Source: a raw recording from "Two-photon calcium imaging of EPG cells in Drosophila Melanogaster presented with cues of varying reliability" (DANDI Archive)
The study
The authors image EPG neurons, the head-direction (compass) cells of the Drosophila central complex, in head-fixed flies walking on an air-supported ball with visual and/or wind cues. They ask how cue reliability shapes the head-direction signal, and how cues are combined and learned.

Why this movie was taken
It is one of many recordings, not chosen for what it shows. Adult female fly 66 (60D05/GCaMP7f) sees a bright stripe rotating in open loop, independent of her turns; its speed, direction and position are not in the file. Her heading on the ball, recorded separately, fluctuates, with a net change of -535 degrees by 27 s. Two-photon imaging of the protocerebral bridge, which runs across the frame; each half maps the full circle of directions. GCaMP7f brightens with calcium, a proxy for activity. Top: fluorescence, mean of 12 planes. Bottom: rise above each pixel's 20th percentile, smoothed; leftover brain movement also shows there. 0 to 29.88 s, 138 frames, about 0.22 s apart, two volumes averaged per frame. Rotated 90 degrees, possibly mirrored; rigid in-plane motion correction; bleaching uncorrected; fixed contrast; scale unknown.

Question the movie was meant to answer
Where along the bridge is EPG activity, and does its position or strength change over time while the stripe rotates and the fly turns?

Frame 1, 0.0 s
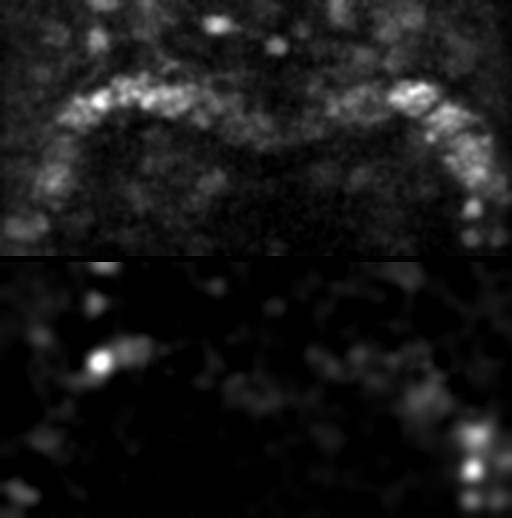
EPG neurons are the fly's compass cells. From other work, each has dendrites in one wedge of the ring-shaped ellipsoid body and an axon in a glomerulus of the protocerebral bridge [PMC5440168]. Mutual excitation and broad inhibition confine activity to one bump on the ring, which appears twice in the bridge, once per half [PMC9477501]. Turning signals, partly through PEN neurons, shift the bump, while visual ring neurons anchor it to landmarks by patterned inhibition [PMC12724720]. Here the stripe rotates independently of the fly's turns, so the two inputs can conflict, and the bump may follow the stripe, her own turning, or a compromise.

GCaMP7f outlines EPG axons along both arms of the bridge, dim near the midline and brighter farther out. Raw brightness partly reflects expression and resting calcium, so the rise above baseline is the better guide to activity. Here that rise does not yet show a readable bump. Its strongest points are a compact spot in one half's outer arm and round spots beyond the other half's lateral end. They are isolated points that do not fill glomeruli, and stray spots also mark the opening of some other recordings of this kind, so they are probably cell bodies or neurites caught before the scan or brain settled. The remaining rise is faint, and the compass position at the start is unknown.

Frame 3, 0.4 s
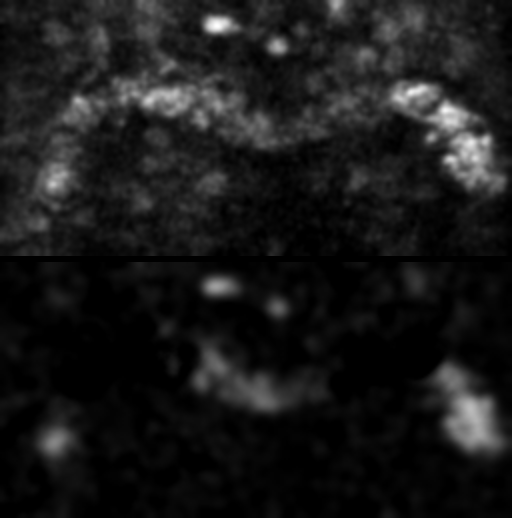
EPG activity now looks like a single compass bump seen in two copies. Calcium is raised in the medial glomeruli of one half and in the lateral glomeruli of the other, about half a bridge apart. From other work, this is the spacing expected for EPG axons tuned to the same direction, because both halves map the circle in the same order, with only a small offset between them [PMC9477501].

The pair is in place by 0.2 s. By 0.4 s the medial rise reaches farther across the midline, and the lateral tip of the first half brightens. Since the circle wraps at the bridge's ends, both could reflect a small bump shift past this boundary, but two frames cannot establish it or separate stripe from turning.

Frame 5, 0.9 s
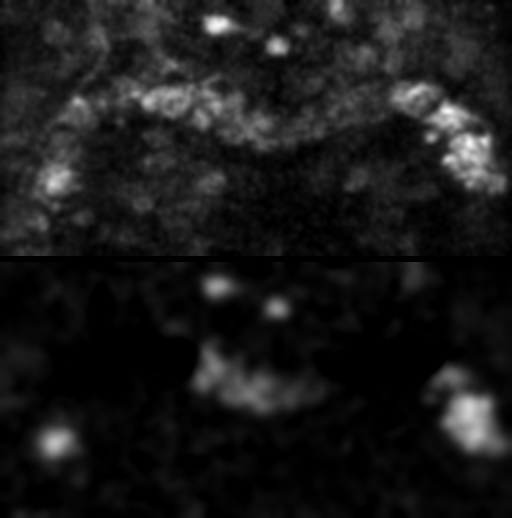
The compass bump holds its heading over this interval, straddling the point where the bridge's map of the circle wraps around. EPG calcium stays raised in the medial glomeruli of one half and the lateral glomeruli of the other, and the first half's lateral tip becomes clearly active, brightening by 0.7 s and easing only slightly by 0.9 s. From other work, that tip and the glomeruli just across the midline serve neighbouring directions on the ring, so these separated patches are expected from one bump at the boundary, not rival bumps.

The tip's rise could mean a small shift past the boundary, but the spread across the midline grows at 0.7 s and then recedes while the opposite lateral patch strengthens slightly. That mix fits a bump mostly holding its place as the balance among its cells changes; slight depth movement could contribute. Mutual excitation probably sustains it. Without stripe or turning traces, its stability cannot say which input it follows.

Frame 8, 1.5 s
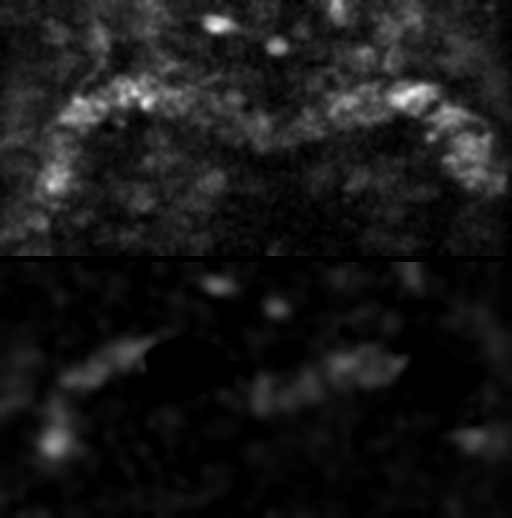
The compass bump now leaves the position it had been holding and moves to a new heading. EPG activity stays put through 1.1 s, then shifts within about 0.4 s. In the first half, the medial rise fades while outer and middle glomeruli next to the already active lateral tip become active. In the other half, the lateral patch collapses as calcium rises from the midline into the middle of the arm.

The matching changes support one bump stepping past the wrap point, since the new activity adjoins the tip and midline zones that were already active. A jump the opposite way is less likely because the glomeruli between the old and new sites do not visibly rise. The lateral patch persists at 1.3 s as the new site begins to brighten, probably because calcium and GCaMP7f lag behind spiking.

The bump is also weaker and broader, perhaps because the new cells are still building up. A rapid turn or the moving stripe could have driven the shift; the movie cannot separate them.

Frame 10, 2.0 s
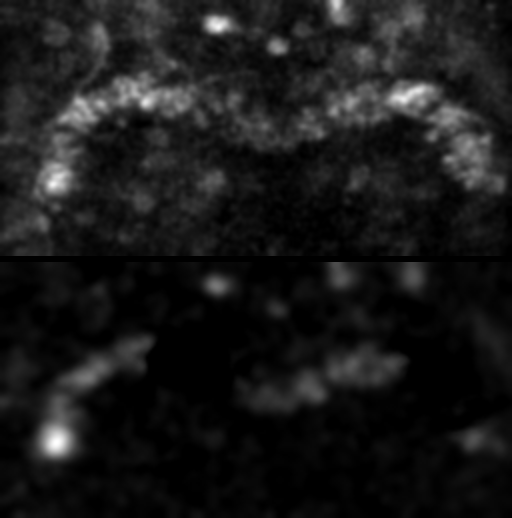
The compass bump stays at its new heading instead of continuing around the circle, and its cells strengthen near the wrap point. EPG calcium still occupies the lateral to middle glomeruli of the first half and the midline to mid-arm glomeruli of the other. The most visible change is at the first half's lateral tip, which brightens sharply by 1.7 s and stays high at 2.0 s. Its matching glomeruli just across the midline look faint, but against their own range they gain nearly as much as the tip. The outer arm and its mid-arm partner rise less and then level off.

Both copies have therefore strengthened, and the imbalance between them is mostly one of brightness: dim midline axons hide a real gain. The extra activity sits close to the wrap point, but the first half's medial glomeruli next to the mid-arm stay quiet, so the bump has not returned to its old place. Late build-up after the move can explain part of the earlier weakness. Slight depth movement, suggested by changing spots outside the bridge, may add to the changes. Mutual excitation and inhibition probably hold the new position.

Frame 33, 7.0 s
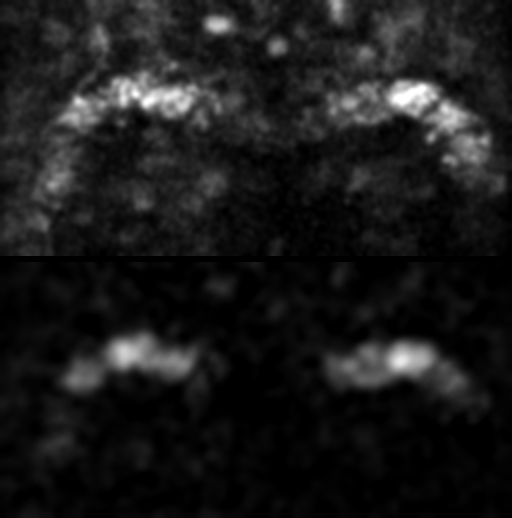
The compass bump starts circling: between 2.0 and 7.0 s it makes about two and a half laps of the bridge's direction map, all one way. EPG activity leaves the first half's lateral tip after 2.4 s, weakens as it passes that half's medial glomeruli, and reaches mid-arm in both halves by about 3 s. It moves through the first half's outer arm back to the tip by 3.7 to 4.1 s, then repeats the same order to mid-arm at 5.0 s. By 5.7 s the tip and midline rise while the outer arm is still active. By 5.9 to 6.1 s the bump has crossed the wrap point into the first half's medial and the other half's lateral glomeruli, and by 7.0 s it is back at mid-arm.

Both copies move together, strengthening the single-bump reading. The pace is uneven, fastest near 2.8 s and across the wrap point near 5.9 s, where calcium lag and frame averaging blur the pattern. This direction opposes the step at 1.5 s, so the bump has reversed.

Her recorded heading swings by up to about 80 degrees from one second to the next but ends within about 12 degrees of its 2 s value. Turning alone is therefore unlikely to drive these laps; the rotating stripe is the better candidate.

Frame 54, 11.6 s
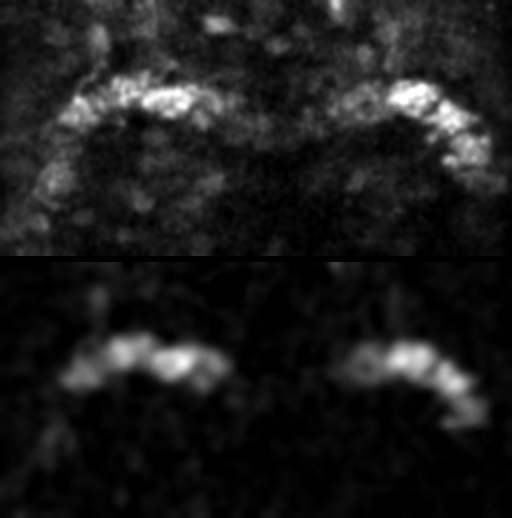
The compass bump now swings both ways and changes shape. EPG activity reaches the first half's outer arm at 7.4 s, backs through mid-arm toward the first half's medial glomeruli by 8.1 s, and returns toward the outer arm by 8.5 s. By 8.9 s it is at the wrap point, and by 9.2 s it has crossed into the outer arm, against the direction of the earlier laps. By 9.8 s it straddles the wrap point again.

From 10.0 to 10.5 s the bump is broad but not weak at its centre: the lateral tip and its partner near the midline stay close to their highest calcium, while weaker calcium spreads over nearly the whole bridge. By 10.9 s activity tightens into two strong patches, in the first half's outer arm and the other's medial-to-middle glomeruli, which hold through 11.3 s. By 11.6 s both copies have moved on, medially in the first half and laterally in the other, and are broader and dimmer.

The outer arm is most active at 7.4, 9.4 and 11.1 s, about every 1.9 s, which suggests a regular input such as the stripe. A stripe turning steadily one way would not alone explain reversals, so her turning or the network's own dynamics probably contribute, unless the stripe reversed. The broad phase may reflect conflicting inputs before inhibition sharpened the bump.

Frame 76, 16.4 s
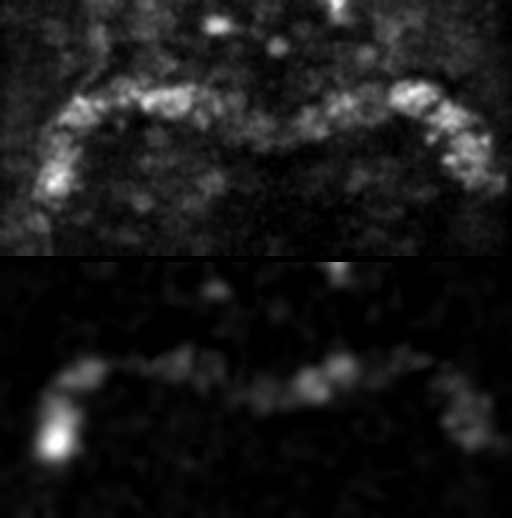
The compass bump pauses, makes most of a lap, then rocks back and forth across the wrap point. From 11.8 to 12.6 s EPG calcium forms strong patches in the first half's middle-to-medial and the other's middle-to-lateral glomeruli. The bump then runs through the outer arm at 13.1 s and across the wrap point by 13.5 s, reaching the first half's medial glomeruli by 14.0 s, the direction of the 5 to 7 s lap. From 14.4 to 14.8 s it reverses into the first half's outer arm and the other's midline-to-middle zone, where it holds at 15.0 s, as in the step at 1.5 s. By 15.7 s activity has returned to the boundary, and by 16.1 s it spreads farther back. By 16.4 s the tip and the glomeruli beyond the midline dominate as the opposite lateral patch fades.

The outer arm peaks at 13.1 and 15.0 s, keeping the beat of about 1.9 s. A rhythmic stripe could set it, with small turns or a change of stripe direction adding the reversals. The pattern at 16.4 s is weaker and less focused than the 12 s bump, perhaps from conflicting inputs. Near 15.5 s, however, the tip and its midline partner are both near their highest calcium, so the midline looks faint on crossings mainly because its axons are dim.

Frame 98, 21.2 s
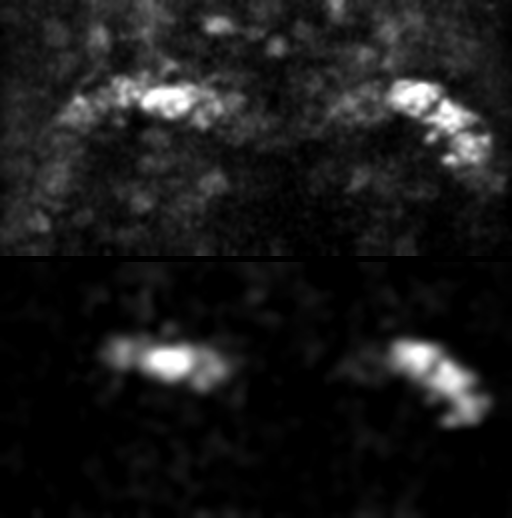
The compass bump swings once more and then settles into a strong, nearly stationary heading. By 16.8 s EPG calcium fills the first half's outer arm and its partner; at 17.2 s it passes into mid-arm and by 17.9 s reaches the first half's medial and the other's lateral glomeruli. It returns through mid-arm to the outer arm by 18.8 s, keeping the 1.9 s beat, then backs into mid-arm. From 19.2 s it stays there until 21.2 s, with the first half's lateral tip and the midline glomeruli quiet.

Within the hold the bump only jitters. At 19.4 s it shifts slightly medially in the first half and laterally in the other, then returns by 19.6 s, with a smaller similar shift at 21.2 s. Because both copies change together while the glomeruli stay in place, brain movement is an unlikely cause.

Mutual excitation and broad inhibition probably hold the bump. Her heading changes by only about 5 degrees from 19 to 20 s, then by about 40 degrees by 21 s, so she was not fully still. If the stripe kept rotating, the bump stopped following it here; a pause or opposing turning signals are alternatives. These mid-arm glomeruli are bright even at low activity, so expression may exaggerate the bump's strength. The tip is dim in raw fluorescence while the bump is elsewhere, so its earlier brightness reported activity.

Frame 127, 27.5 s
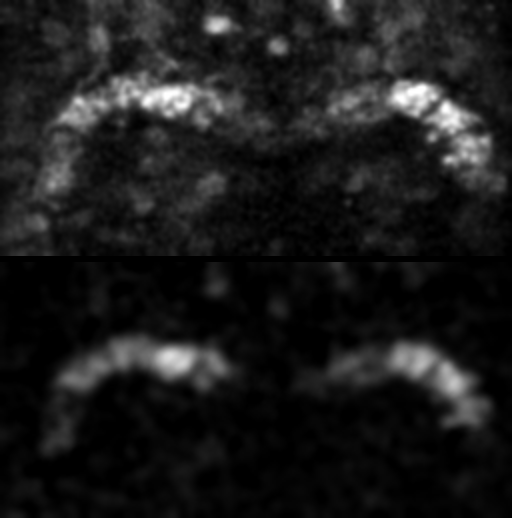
The compass bump leaves its long hold and swings widely again. From 21.4 s EPG activity drifts toward the first half's medial and the other's lateral glomeruli and dims by 22.5 s. At 22.7 s the outer arm and its partner light up while the old site is still fading; at 22.9 s both sites are active together, so the bump may jump rather than glide here, though lag and frame averaging could mimic this. By 23.1 s it is at the wrap point. It passes mid-arm to the outer arm by 24.4 s, is diffuse at 24.6 s, and returns to the boundary by 24.9 s.

Activity stays there to 25.7 s, and by 26.2 s occupies the outer arm and the other half's medial-to-middle glomeruli. It probably crossed the wrap point, since mid-arm does not rise in the first half, but the dim, mixed pattern at 26.0 s leaves the route uncertain. From 26.6 s the bump sweeps about three-quarters of the circle: through the tip and midline, to the first half's medial and the other's lateral glomeruli by 27.0 s, and to mid-arm by 27.5 s, the direction of the 5 to 7 s lap.

Outer-arm activity peaks at 22.7, 24.4 and 26.4 s, so the 1.9 s beat resumes. Her heading changes by only about 46 degrees from 26 to 27 s, so turning alone is a poor explanation for this sweep. The tip brightens and fades as the bump passes.

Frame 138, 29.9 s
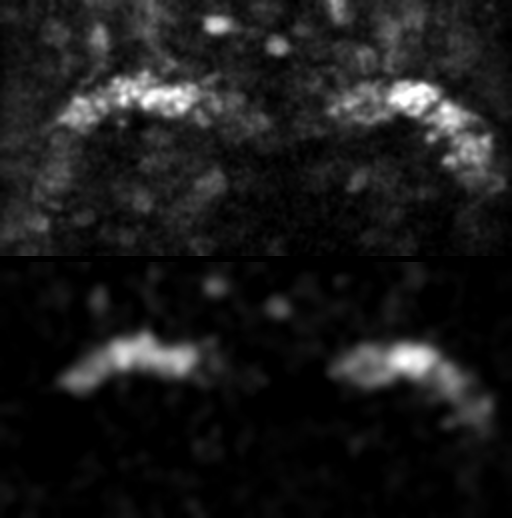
The compass bump finishes its sweep, sharpens and pauses, then swings away and comes back without crossing the wrap point. By 27.9 s the trailing EPG activity in the other half's lateral glomeruli has cleared, leaving two compact, strong patches in the first half's middle-to-outer glomeruli and the other's medial-to-middle ones. The 27.5 s breadth was therefore transient, and inhibition probably trimmed it as the bump settled.

The bump holds through 28.4 s, then reverses. By 28.8 s both copies shift medially in the first half and laterally in the other, and they continue until 29.4 s, roughly a third of the circle in all. By 29.9 s about two-thirds of that shift is undone, with weak calcium still in the other half's lateral end, probably GCaMP7f lag.

The first-half copy looks fainter at 29.4 s, consistent with dim axons near the midline. The outer arm peaks at 28.4 s and rises again at 29.9 s, close to the beat of about 1.9 s seen since 3 s. That regularity favours a rhythmic drive such as the stripe, but her turning could share the rhythm, and her heading is not available here. The movie shows a mobile bump that varies in strength; it suggests, but cannot prove, which input moves it.

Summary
EPG neurons hold the fly's heading as one bump of activity, known to arise from mutual excitation and broad inhibition and to be moved by turning signals and visual input. The bump appears twice in the bridge, and both copies moved together almost throughout. It held near the wrap point until 1.1 s, stepped across it by 1.5 s, then made about two and a half laps one way from 2.0 to 7.0 s. It swung both ways until 9.8 s, broadened at the wrap point until 10.5 s, and tightened by 10.9 s. It paused near 12 s, made most of a lap by 14.2 s, and rocked across the wrap point to 16.4 s. After another swing it held mid-arm from about 19 to 22 s. It then swung widely again, sweeping about three-quarters of the circle from 26.2 to 27.5 s. After a pause it moved about a third of the circle and partly returned by 29.9 s.

Beneath this irregular path is a regular beat: along both halves, calcium rises and falls about every 1.9 s. The kymograph, which follows only the outer glomeruli of one half, shows part of it.

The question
The movie answers where and whether: EPG activity usually occupies two matching bridge zones, and both their position and strength change. Position is shown by 1.5 s (first half's outer arm, other half's midline to middle), 7.0 s (mid-arm in both) and 21.2 s (farther medial in the first half, farther lateral in the other). Strength is best compared at one place: the same outer arm is only about a third as active, on its own scale, at 1.5 s as at 28.4 s, so unequal expression cannot be the whole reason. At 26.0 s the bump nearly vanishes for one frame. Kymograph changes near 10 and 12 s mainly show the bump moving.

Whether stripe or turning drives these changes is not proved, but the stripe is the better candidate for the beat. Her heading, sampled once a second, typically changed by about 40 degrees while the bump moved more than 100, and the two were uncorrelated. Finer turning data would be needed to exclude her turns. The first frame is unreliable.

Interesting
1. The bump returns to the outer arm every 1.9 s. I am now confident of the recurrence and its regularity. Two other flies seeing an open-loop stripe show nearly the same period, one as clean one-way laps. In a third the bump cycles about every 3.9 s, even during 6 s when she barely turns, so a moving stripe can probably drive it. A fourth drifts slowly without the beat, so the beat is not built into the imaging. In this fly the beat on average travels in the direction of the laps, but reversals often interrupt it. Test: compare bump phase with stripe and finely sampled heading traces.

2. The bump is broad near 10 s, then tightens by 10.9 s. Its centre, at the tip and midline, stays near its highest calcium, so the bump widened rather than collapsed. Conflicting cues might cause this, but walking speed, fast movement blurred by averaging, or depth motion could too. I am fairly confident of the change, not the cause. Test: compare bump width and height with cue mismatch, bump speed and walking speed, using a second, calcium-insensitive fluorophore to track motion.

3. The bump stays about 3 s near one heading from 19 s, almost skipping a beat. She turned about 50 degrees in all, mostly between 20 and 21 s, so she had not simply stopped; the stripe may have paused, or the inputs balanced. The hold is clear; its cause is unknown. Test: align similar holds with both traces, then repeat in darkness.

